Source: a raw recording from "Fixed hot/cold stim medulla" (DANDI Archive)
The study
The authors image live larval zebrafish by two-photon microscopy while the water flowing past them is warmed and cooled, and ask how neurons of the medulla represent hot and cold.

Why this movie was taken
It is one of many; planes were recorded one after another, each in its own run of the temperature sequence. This is fish 92 (5 days post fertilisation, nac -/-; Elavl3-H2B:GCaMP6s), plane index 7, aimed at the medulla; neighbouring regions may be included. GCaMP6s sits in neuronal nuclei: each small spot is a nucleus, brighter when its neuron is active. One grey panel, 0.893 µm per pixel; 171 frames, each a 6.3 s average (15 raw frames), 0-1068 s, so fast events are blurred. No motion or bleaching correction; the focal plane may drift, speckle is photon noise, contrast is fixed, and orientation may be rotated or mirrored. Approximate water temperature (°C): 24.5 at start; 18.8 by 79 s; 24.5 by 104 s; 23.5 by 137 s; 30.0 by 164 s; 27.7 by 193 s; 32.7 by 222 s; near 31.7 to 309 s; 18.3 by 413 s, held to 499 s; 24.5 by 541 s, held to 628 s; 31.7 by 660 s, held to 736 s; 25.5 by 807 s; 24.2 by 868 s; 18.5 by 925 s, held to 971 s; 28.2 by 1009 s, held to 1025 s; 24.5 by 1051 s; 28.7 at end. Not chosen for its content; it may be uneventful.

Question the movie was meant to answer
Does the fluorescence of nuclei in this plane change with water temperature, and if so, where and when?

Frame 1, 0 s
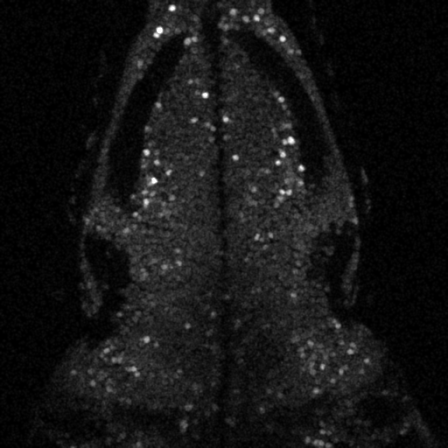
This is the hindbrain of a 5-day-old zebrafish larva cut in one horizontal plane: two mirrored halves of packed neurons meet at a midline nearly empty of labelled nuclei. The broad lobes are probably cerebellum or rostral hindbrain, and the tapering end the caudal medulla, although the plane alone does not settle this. The dark lateral pockets, rimmed by thin bands of cells, are probably neuropil, where axons and dendrites lack the nuclear-targeted GCaMP6s.

In other larval zebrafish studies, trigeminal sensory neurons detect skin temperature and pass it to the hindbrain, where some cells follow warming, others cooling, and some the rate of change; downstream motor circuits then adjust swimming. Spiking admits calcium that reaches the nucleus and brightens GCaMP6s, with slow decay. Cooling to about 19 °C, then warming past 30 °C, will test which neurons here respond.

At about 24.5 °C, most nuclei are dim. Brighter ones are sparse, lying along the medullary neuropil borders on both sides, near the midline, in the outer bands and in the broad lobes. They may be tonically active neurons or simply cells with more indicator; a single frame cannot distinguish these, nor reveal temperature tuning. This frame is therefore the baseline.

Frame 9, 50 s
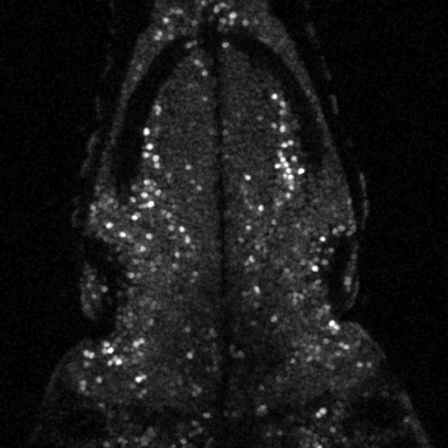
Neurons across the hindbrain are becoming more active, probably as the water cools toward 18.8 °C at 79 s. At 19-25 s few nuclei between the lateral neuropil pockets are bright. By 31 s nuclei beside one pocket are lighting up, and by 44-50 s many scattered cells on both sides of the midline have joined, more densely on that side. In the broad lobe on the same side a cluster brightens abruptly by 44 s, and some of its cells have already dimmed at 50 s, so the population does not follow one shared time course.

Individual nuclei brighten while their neighbours stay dark, as expected from calcium entry in selected neurons. Cold-driven trigeminal input could recruit them, but arousal, swimming or spontaneous firing could too; repeated cooling will discriminate.

The rows along the medullary neuropil were bright by 6-19 s and changed less afterwards. The focal plane shifted early, so 19-25 s is a better baseline than 0 s.

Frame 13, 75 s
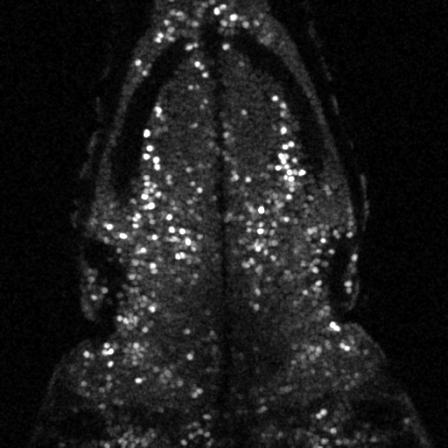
Cooling now coincides with a bilateral recruitment of hindbrain neurons, a brief burst on top of a more lasting response. By 57 s, within one averaged frame, many nuclei between the lateral pockets brighten in roughly matching territories on both sides of the midline. The one-sided bias I noted earlier was therefore transient. Many dim again by 63-69 s, as expected if a short volley of spikes ended and nuclear calcium fell, but a scattered chain of cells in each half stays bright through 75 s.

The lasting cells could follow the cold itself, while the burst may mark a swim attempt or arousal; slight smearing of nuclei at 57 s fits movement but does not prove it. By 75 s a second, more distributed rise adds cells near the midline, along the lateral pockets and at the tapering end, with the water near its coldest. Rewarming should show whether the persistent cells switch off.

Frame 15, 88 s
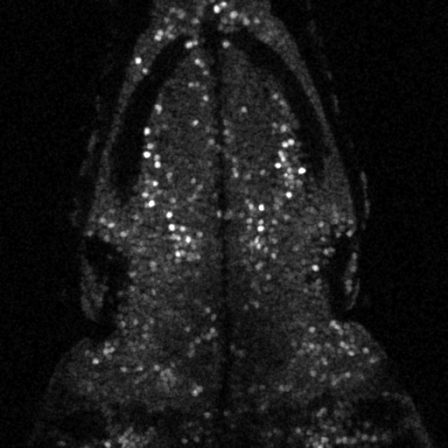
Many hindbrain neurons are switching off as the water passes its coldest point (79 s) and rewarms, which is what input that signals cooling or cold would do. Cells bordering the lateral pockets begin to dim by 82 s, and by 88 s most have faded on both sides. In contrast, a compact group in each half, between the pockets and the midline, and several cells along the medullary neuropil stay bright.

The fading cells probably lost their drive when cooling stopped, while the bright ones may still be driven by cold, be tonically active, or hold calcium that clears slowly. The water is still cool, so loss of the falling-temperature signal explains the early dimming better than a return to warmth, though decay of the 75 s burst would look similar.

A few nuclei near the midline and in one broad lobe brighten at 88 s, possibly warming-responsive neurons; a slight tissue shift, possibly also in depth, means some could simply have entered focus and some dimming be exaggerated.

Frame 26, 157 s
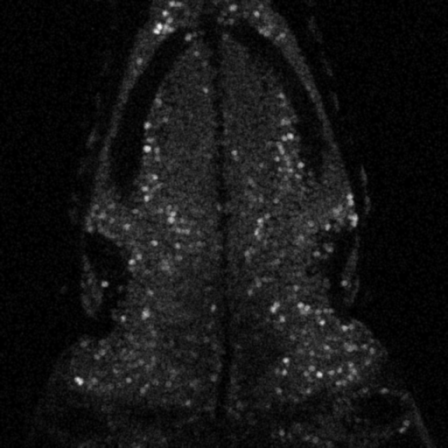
Warming appears to withdraw drive from the hindbrain neurons most active in the cold, and a brief burst then interrupts the lull. The compact groups between the lateral pockets and midline lose most of their bright cells by 113 s, after the water regains 24.5 °C; a few persist in each half. Their fading behind the pocket-bordering cells fits cold-level coding, or simply slow nuclear calcium clearance.

At 119 s, in one averaged frame and with the water near 24 °C and almost steady, neurons across both halves fire together. The medullary neuropil rows rise by about 40-50%, many cells between the rows and midline light up, and the compact groups and outer bands join. Most of these cells are dim again by 126-132 s, though the rows stay somewhat raised until 138 s and fade by 157 s as the water heats toward 30 °C. So large and brief a bilateral response to so slight a cooling suggests an arousal or swim command, or spontaneous activity, and argues against steady tonic firing in the rows.

By 157 s, scattered neurons brighten in one broad lobe and next to it, with fewer on the other side: possible warming responders. The tissue has shifted, probably in depth too, so some gains and losses may be focal; repeated heating will test them.

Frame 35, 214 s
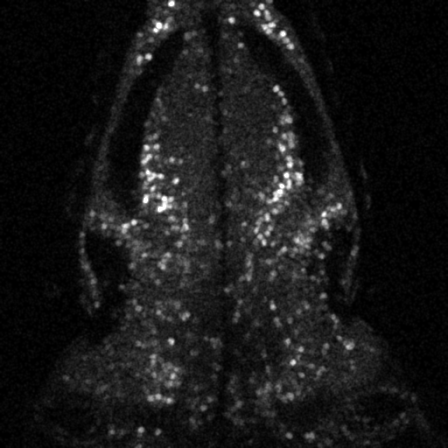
Renewed heating toward 32.7 °C coincides with the strongest recruitment since the cold: between 201 and 214 s neurons lining the medullary neuropil brighten on both sides, their mean signal rising by about 60-90%. The active rows thicken and continue into the chains of cells between the lateral pockets and midline, and cells in the outer caudal bands join. Across the plane this is still weaker than the response at 57-75 s. The rows barely changed at 163 s, near 30 °C, yet they are already brightening at 207 s at about the same temperature, so a fixed threshold does not explain them. Heat that accumulates, noxious-heat input recruited late, or an escape attempt could.

These rows also lit up in the 119 s burst at about 24 °C, so heat is not their only drive; arousal or motor drive might explain both.

Scattered lobe neurons fade by 188-201 s, as the water eases to 27.7 °C, while a compact cluster appears in one lobe; most of the scattered cells do not return at 214 s, weakening their case as warming responders. The nuclei in view there have changed, indicating a depth shift that may add to the apparent recruitment; the sustained hot period will test it.

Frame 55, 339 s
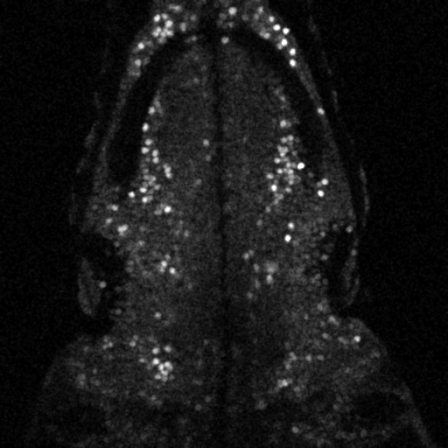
Hindbrain neurons are sorting into brief, sustained and slowly building responders to the long heat period near 31.7 °C. The chains between the lateral pockets and midline weaken unevenly from 232-258 s onward while the water stays hot, as adaptation or the end of a heating- or movement-linked burst would produce. The rows along the medullary neuropil instead stay bright on both sides to 320 s, then thin and dim by 339 s, with the water roughly 28 °C and falling. Their persistence makes a single escape attempt an incomplete explanation; sustained heat drive or prolonged arousal fits better.

The outer caudal bands build more slowly, reaching about 50-75% above their 201 s level by 258 s, and remain raised at 339 s as cooling begins. That fits sustained heat drive with slow onset and offset, unless deeper band cells simply moved into view.

A few isolated cells beside the rows and nearer one pocket grow brighter by 339 s. Some were already active at 276-295 s in hot water, so cooling cannot be their only drive.

Depth drift has changed which cells are in view, especially in the lobes and caudal end, so some gains and losses are uncertain; deeper cooling will test these sets.

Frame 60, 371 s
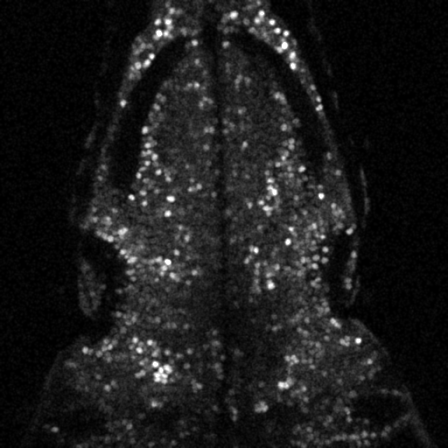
Falling temperature is now recruiting hindbrain neurons on both sides, first slowly and then in a step. From 352 to 364 s, cells bordering the lateral pockets, more clearly on one side, and a few near the midline between the broad lobes brighten gradually. At 371 s, within one averaged frame, both pocket borders, the chains medial to them, the outer bands and the midline-flanking cells of the tapering medulla join.

The water is only about 24 °C, near the starting temperature at which most of these territories were quiet, so their drive is probably the fall itself rather than absolute cold. The step resembles the bilateral burst of the first cooling, but an arousal or swim command could again underlie it.

The medullary neuropil rows dim through 364 s, most clearly on one side, as expected when heat drive is withdrawn, then rise slightly on both sides at 371 s with the rest of the population. Several isolated bright nuclei stay recognisable, so a depth shift is unlikely to explain the whole increase, though it may contribute.

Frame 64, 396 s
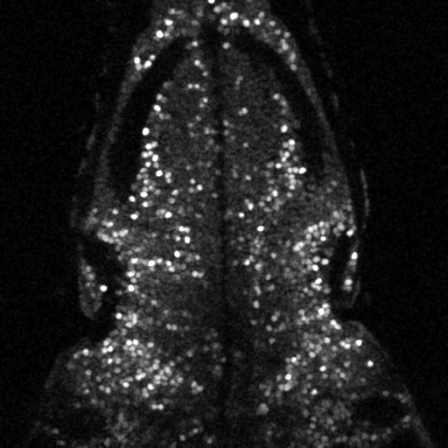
The 371 s step opens a growing, sustained recruitment as the water cools to nearly 20 °C. A few cells medial to the pockets fade by 377-383 s, as after brief spiking, but the population does not fall back: signal along both pocket borders climbs in almost every frame and by 396 s is about 60% above its 371 s level, and a transverse row and small group in one half strengthen. The lasting cells probably combine falling-temperature drive with cold-level drive; holding the water cold should separate the two.

Cells along the medullary neuropil rows brighten again, from 383 s and on both sides by 389-396 s, so their earlier dimming was not simply loss of heat drive: the rows may mix hot- and cold-driven neurons, or follow arousal at both extremes.

In the broad lobes, the compact bright cluster softens while surrounding neurons on both sides brighten steadily across the whole interval. The nuclei in view also change there and in the outer caudal bands, so a depth shift may contribute to the lobe gains and the dimming of one band.

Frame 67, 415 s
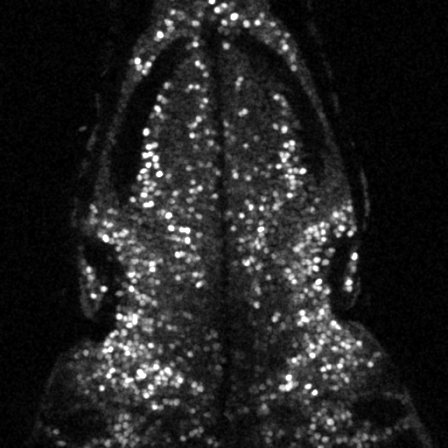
As cooling reaches its floor near 18.3 °C, the hindbrain shifts toward a cold-activated state shared by many neurons rather than switching off. In the broad lobes, densely packed cells brighten from 402 to 408 s and stay bright at 415 s, most strongly on one side. Cells bordering both pockets and small groups in each half between the pockets and midline also strengthen, as do several midline-flanking medullary cells. This build-up over successive frames fits sustained cold-related drive plus slow nuclear calcium accumulation better than one brief motor burst.

The transverse row I counted among the lasting cells instead loses most of its signal by 402-408 s, so it was probably transient, although neighbouring nuclei changing there suggest a depth shift could contribute. The medullary neuropil rows stay active on both sides, consistent with mixed tuning or arousal at both extremes.

Cooling has only just stopped, so cold-level and falling-temperature drive cannot yet be separated; the cold hold will do that.

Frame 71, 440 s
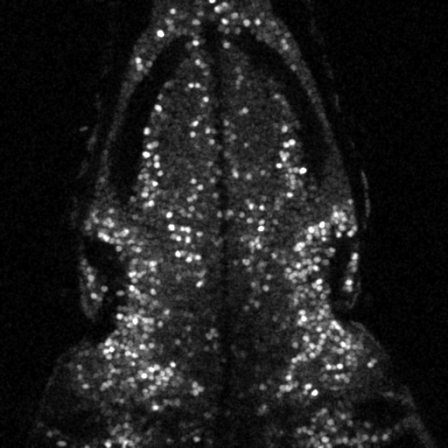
With the water held near 18.3 °C, the cold-activated hindbrain population is separating into adapting and persistent cells. Many densely packed neurons of the broad lobes dim gradually from 421 to 440 s on both sides, as do some along one lateral pocket and a few in a short chain near the midline in the opposite half. Since the temperature is no longer changing, their fading probably reflects lost falling-temperature drive or adaptation, with nuclear calcium clearing slowly.

A compact group between pocket and midline in one half stays bright with only modest loss, and neurons bordering the opposite pocket remain strongly active, making these the better candidates for signalling cold level. The medullary neuropil rows thin but retain many active cells on both sides, so their response is not locked to temperature change alone.

Individual nuclei in the lobes and near their far edge also change, so a small depth shift may exaggerate the losses; recognisable cells that dim in place support real adaptation.

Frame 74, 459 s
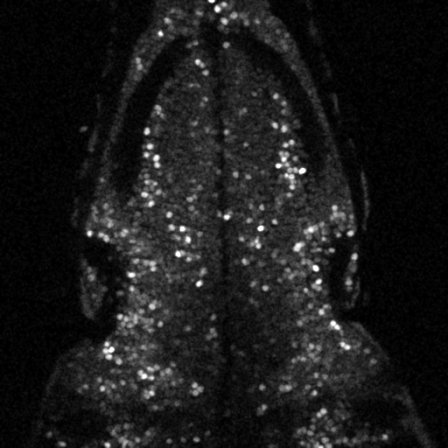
The cold-activated hindbrain population keeps adapting although the water stays near 18.3 °C, leaving a sparse set of persistent neurons. Broad-lobe cells and those bordering both lateral pockets dim stepwise through 446 and 452 s to 459 s, on both sides. This includes the pocket border I had favoured as signalling cold level, so most of those cells adapt too, only later. Fading that continues over 40 s after cooling stopped is probably too slow for calcium clearance alone; waning sensory input, synaptic depression or inhibition could each produce it.

A few cells in the compact group between pocket and midline, and isolated neurons beside the opposite pocket, stay bright among dimming neighbours, which argues against bleaching or wholesale defocus. They are now the better cold-level candidates. Midline-flanking medullary cells in one half fade by 452-459 s, whereas the medullary neuropil rows persist, thinning on one side and holding or strengthening on the other. One midline nucleus brightens at 459 s, possibly spontaneously.

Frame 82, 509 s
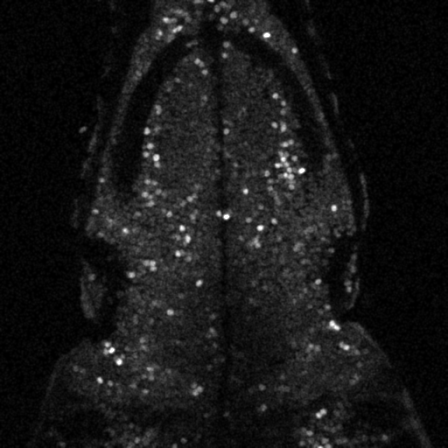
Neurons with adapting cold responses have now largely fallen silent, and most of that loss came before rewarming. Broad-lobe and pocket-border cells kept dimming on both sides through 490 s while the water stayed near 18.3 °C, so they probably adapt to constant cold or lose a slowly decaying cooling signal. Further fading by 509 s, near 20 °C, may add withdrawal of cold drive.

The compact groups between the pockets and midline in both halves stay recognisable and bright through 503 s, then soften slightly at 509 s. They remain the best cold-level candidates, though tonic firing is still possible. The medullary neuropil rows persist with modest dimming.

Several outer caudal band cells brighten on both sides by 503 s, just as warming begins; they may respond to warming, although a depth shift could also bring them into view. One lobe neuron flares at 503 s and fades by 509 s. The midline nucleus seen at 459 s goes dark by 477 s and returns by 490 s at constant temperature, supporting spontaneous firing.

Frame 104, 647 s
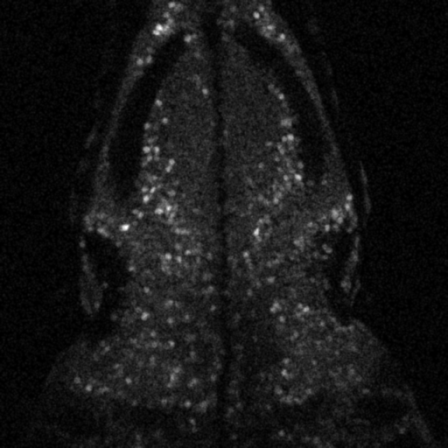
Rewarming first quiets the hindbrain, and renewed heating then appears to recruit it widely. By 534 s, near 23.5 °C, the compact groups between the pockets and midline have dimmed on both sides, as have many scattered cells. Core cells of both groups then recover to an intermediate level between 553 and 622 s, with the water held near 24.7 °C. That fits a graded signal of cold that dips further while the water is warming; tonic firing briefly suppressed by warming would also fit. The medullary neuropil rows stay active throughout, so they need neither heat nor cold. The midline nucleus is bright at 547-559 s and faint by 603 s, probably spontaneously.

At 572 s, with temperature steady, cells medial and lateral to both rows and in the compact groups brighten together for one averaged frame, and most are dim again by 584 s. This resembles the 119 s burst and has no temperature change to explain it, so arousal, a swim attempt or spontaneous activity is more likely.

By 647 s, at roughly 29 °C and rising, the rows extend into chains toward the midline on both sides, while cells bordering the pockets, in the caudal bands and across the lobes brighten. This resembles 214 s at a slightly lower temperature, favouring warming rate or arousal over a fixed threshold. However, the familiar row cells have been replaced, so a depth shift contributes.

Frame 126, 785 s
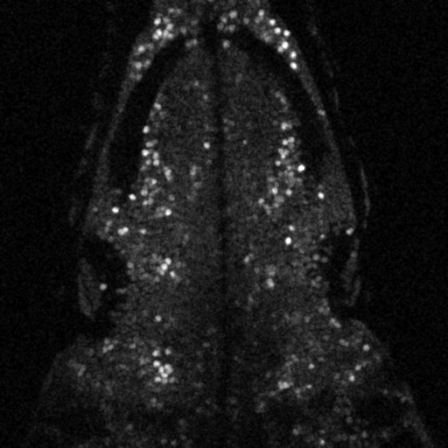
Hindbrain neurons repeat the sustained response of the first long heat period. The medullary neuropil rows step up on both sides at 653 s, near 30 °C, and stay bright, though pulsing, through 741 s with the water near 31.7 °C, then thin by 760-785 s as it cools to roughly 27 °C. The outer caudal bands build more slowly, gaining about 65% between 660 and 741 s, and stay bright into cooling. This repetition supports sustained heat drive on top of ongoing activity, although heat-induced arousal remains possible.

The chains between pocket and midline do not adapt as they seemed to before: they keep pulsing through 735 s and weaken only at 741-748 s, as the heat hold ends. Pulses shared with the rows could reflect repeated swim attempts, or small movements of the tissue.

A few isolated neurons beside the rows and near the pockets are bright at 760-785 s in the same positions as at 339 s. Most were already active by 704-735 s and some strengthen as cooling begins, so heat may prime cells that cooling then boosts.

The scattered lobe cells of 647 s largely disappear by 691 s as different nuclei come into view, so I probably overstated that widespread recruitment; depth shift contributed substantially.

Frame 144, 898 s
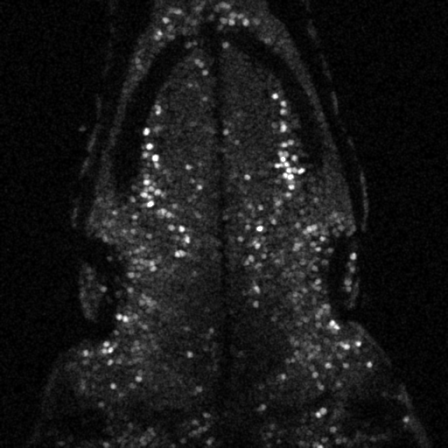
Renewed cooling is again recruiting a bilateral hindbrain population, this time gradually rather than in one burst. Mirrored chains flanking the midline, level with the lateral pockets, emerge at 842-861 s while the water only eases toward 24.2 °C. The same recognisable nuclei then brighten through 880-898 s as steep cooling takes it to roughly 21 °C. Their appearance may owe something to a depth shift, but brightening in place fits real cooling drive, as does the concurrent rise along the pocket borders and lateral lobes.

The medullary neuropil rows, thinned at 804 s, strengthen on both sides by 880-898 s. This repeats their rise at 390-396 s and supports mixed hot and cold input or arousal at both extremes.

The outer caudal bands stay bright to about 823 s, then fade by 861-898 s, compatible with slow loss of heat drive. The compact lobe cluster also dims after 804 s and is gone by 861 s, but different nuclei now surround its site, so defocus may explain much of both losses.

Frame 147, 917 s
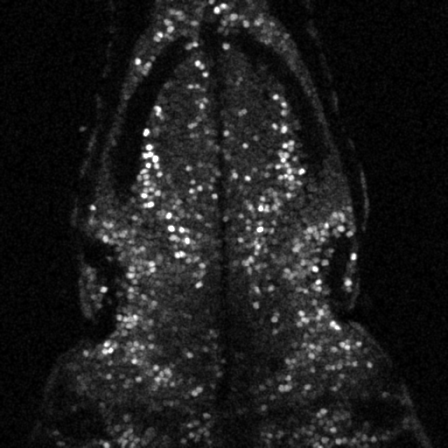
Cooling now drives a rapid, bilateral hindbrain burst on top of the gradual recruitment I described at 898 s, as the water falls from about 21 to 19 °C. Little changes by 905 s. At 911 s, cells between the medullary neuropil rows and midline light up in both halves and a cluster in one broad lobe flares. By 917 s that cluster has softened, while neurons along both pocket borders, the lobes and the outer caudal bands brighten. Familiar chain nuclei stay in place and in focus, so real activity explains most of this.

Steps at 57 and 371 s came at different temperatures, so a fixed cold threshold is unlikely. Falling-temperature drive probably builds until it triggers an arousal or swim-related volley, though no tail behaviour is available to confirm that.

The rows diverge, one strengthening and the other easing slightly. The caudal bands' return shows that heat is not their only drive.

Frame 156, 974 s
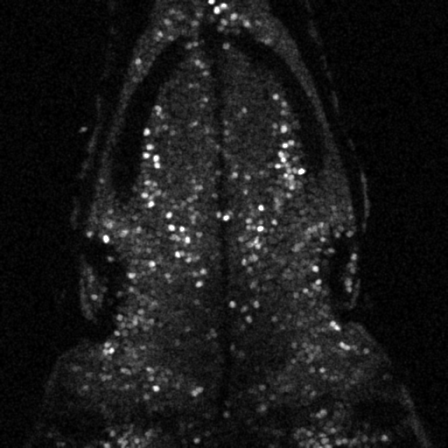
Holding the water near 18.5 °C again splits the hindbrain's cold response into adapting and persistent cells, repeating the first cold hold. The pocket borders, broad lobes and outer caudal bands stay widely active through 930-936 s, after cooling stops, then fade on both sides from 942 s to 974 s. Most of this loss precedes rewarming, so it favours adaptation or a decaying cooling signal over withdrawal of cold. The decline is too gradual to be only the end of the 911-917 s burst.

The compact groups between pockets and midline lose some of their weaker members, more in one half, but a bright core in each half drops only about a tenth between 942 and 974 s. These nuclei stay in focus among dimming neighbours, arguing against bleaching or general defocus. Cold-level drive fits, but so does tonic firing. The medullary neuropil rows thin on one side and hold better on the other.

A midline nucleus instead brightens from 942 s and is strongest by 967 s. It occupies the same place beside the same neighbour as the nucleus noted at 459 s, so a delayed cold response repeated in both holds becomes possible, although its activity at 24.5 °C still favours spontaneous firing.

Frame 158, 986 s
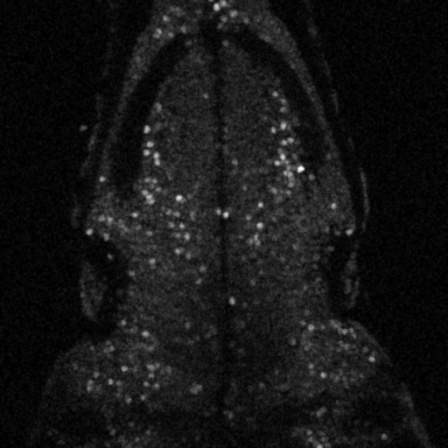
Rewarming is quickly withdrawing drive from the hindbrain's remaining cold-active neurons. By 980 s cells along both pocket borders and in the compact groups medial to them have dimmed, and by 986 s, near 22 °C, most pocket-border cells are lost in the background. The compact-group nuclei fade in place on both sides after holding steady through the cold. That repeats 534 s and fits cold-level drive, although tonic firing suppressed by warming would look the same.

The medullary neuropil rows dim but persist, and one midline nucleus outlasts its fading neighbours.

A few neurons oppose the trend. A lobe cell flares at 980 s and softens by 986 s, much like the flare at the previous rewarming, and isolated cells near one row and beside the pockets brighten at 986 s. These may respond to warming. The many newly distinct lobe nuclei on both sides are less convincing, because a depth shift is evident there and probably exaggerates some losses elsewhere too.

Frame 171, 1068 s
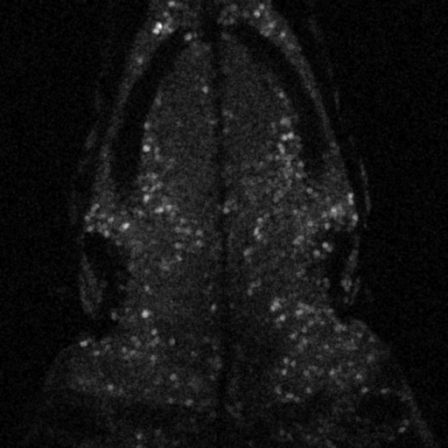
The hindbrain's compact groups between the pockets and midline dim with warming and partly return with mild cooling, as a graded signal of cold would. Their core cells fade on both sides by 999-1011 s, as the water reaches 28.2 °C, and recover modestly by 1043 s near 25.7 °C, well below their level in the cold. Falling-temperature drive, or tonic firing held down by warmth, would look similar over so short a change. The medullary neuropil rows stay active through both, again needing neither extreme.

At 1030 s a small cluster and many lobe cells flare in one half only; that asymmetry suggests turning-related or spontaneous activity. At 1055-1062 s, at about 25-27 °C as cooling gives way to warming, dense populations medial to both rows brighten together, and they have largely faded by 1068 s. The burst resembles those at 119 and 572 s, also at mild temperature, which strengthens the arousal or swim reading, though tail movement was not recorded.

By 1068 s one pocket border and the lobe on that side are brighter, possibly from rewarming, but the tissue has shifted abruptly and the nuclei in view have changed, so depth may explain this and part of the fading.

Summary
Skin temperature probably reaches this hindbrain plane through trigeminal and other sensory input, and spiking then raises nuclear calcium. Most nuclei were dim at 0 s. Each cooling recruited neurons on both sides along the lateral pocket borders, medial to them and in the lobes (57-75, 371-415 and 880-917 s), most strongly in the second. During the two cold holds most of these faded before rewarming (421-490 and 942-974 s), as expected of adaptation or a decaying cooling signal. A core of compact-group cells between the pockets and midline persisted, dimmed with rewarming by 534 and 986 s, then settled at an intermediate level near 24.5 °C.

Heating strengthened the medullary neuropil rows (207-214 and 653 s onward) and, more slowly, the outer caudal bands. Both stayed bright through the hot periods; the rows thinned as the water cooled and the bands lagged behind. The rows were also active in cold and near 24.5 °C. One- to two-frame bilateral bursts at 119, 572 and 1055-1062 s came at mild temperatures. The system thus mixes transient, sustained and ongoing activity, perhaps shaped by arousal or swimming.

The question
Yes for cold, and probably for heat. Pocket borders reached about three to four times their starting level at 415-421 s, similar territories responded in all three coolings, and many of the same nuclei came back. Three other planes of this fish and one plane of another fish also brightened in each cooling. Heat is less certain, because the tissue moves with temperature: position within the plane tracks it, and in a shallower plane of this fish the long heat periods bring tissue like that seen here into view. Yet at roughly matched depth the rows in that plane at 31.7 °C stood out about twice as strongly as the rows here at 28 °C, so depth shift probably does not explain their heat response; the bands remain untested. Compact-group cores varied inversely with temperature, although at 0-25 s they were dim at 24.5 °C, so history or depth matters too. Mild-temperature bursts show that temperature is not the only drive. Hot and cold tuning cannot be compared cell by cell, and tail movement was not recorded.

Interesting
1. Brief bilateral bursts occurred at 57, 119, 572, 911 and 1055-1062 s. Those at 119, 572 and 1055 s came near 24-27 °C, one of them at constant temperature; the step at 371 s instead grew into a lasting response. They could be swim or arousal commands, some triggered by thermal drive. Moderately confident that they are neural, low confidence about cause. Record the tail during faster imaging, and compare paralysed fish using fictive motor recordings.

2. Isolated neurons beside the rows and pockets were bright as hot water began to cool (339 and 760-785 s), in matching positions both times. Most were already active in heat and some strengthened with cooling. They could signal heat with a slow offset, relief from heat, or a mix of heat history and falling temperature. Moderate confidence in the repeat, low in mechanism. Give identical cooling ramps from hot and neutral baselines with volumetric tracking.

3. Compact-group core cells were brightest near 18 °C, intermediate near 24.5 °C and dim at 27-29 °C, with an extra dip during rewarming (534 s). They may report cold level with a rate component, or be tonically active cells inhibited by warmth. Moderately confident in the pattern, low in mechanism. Apply small steps both ways in motion-corrected volumes, record spikes, and silence warm-responsive or inhibitory inputs.

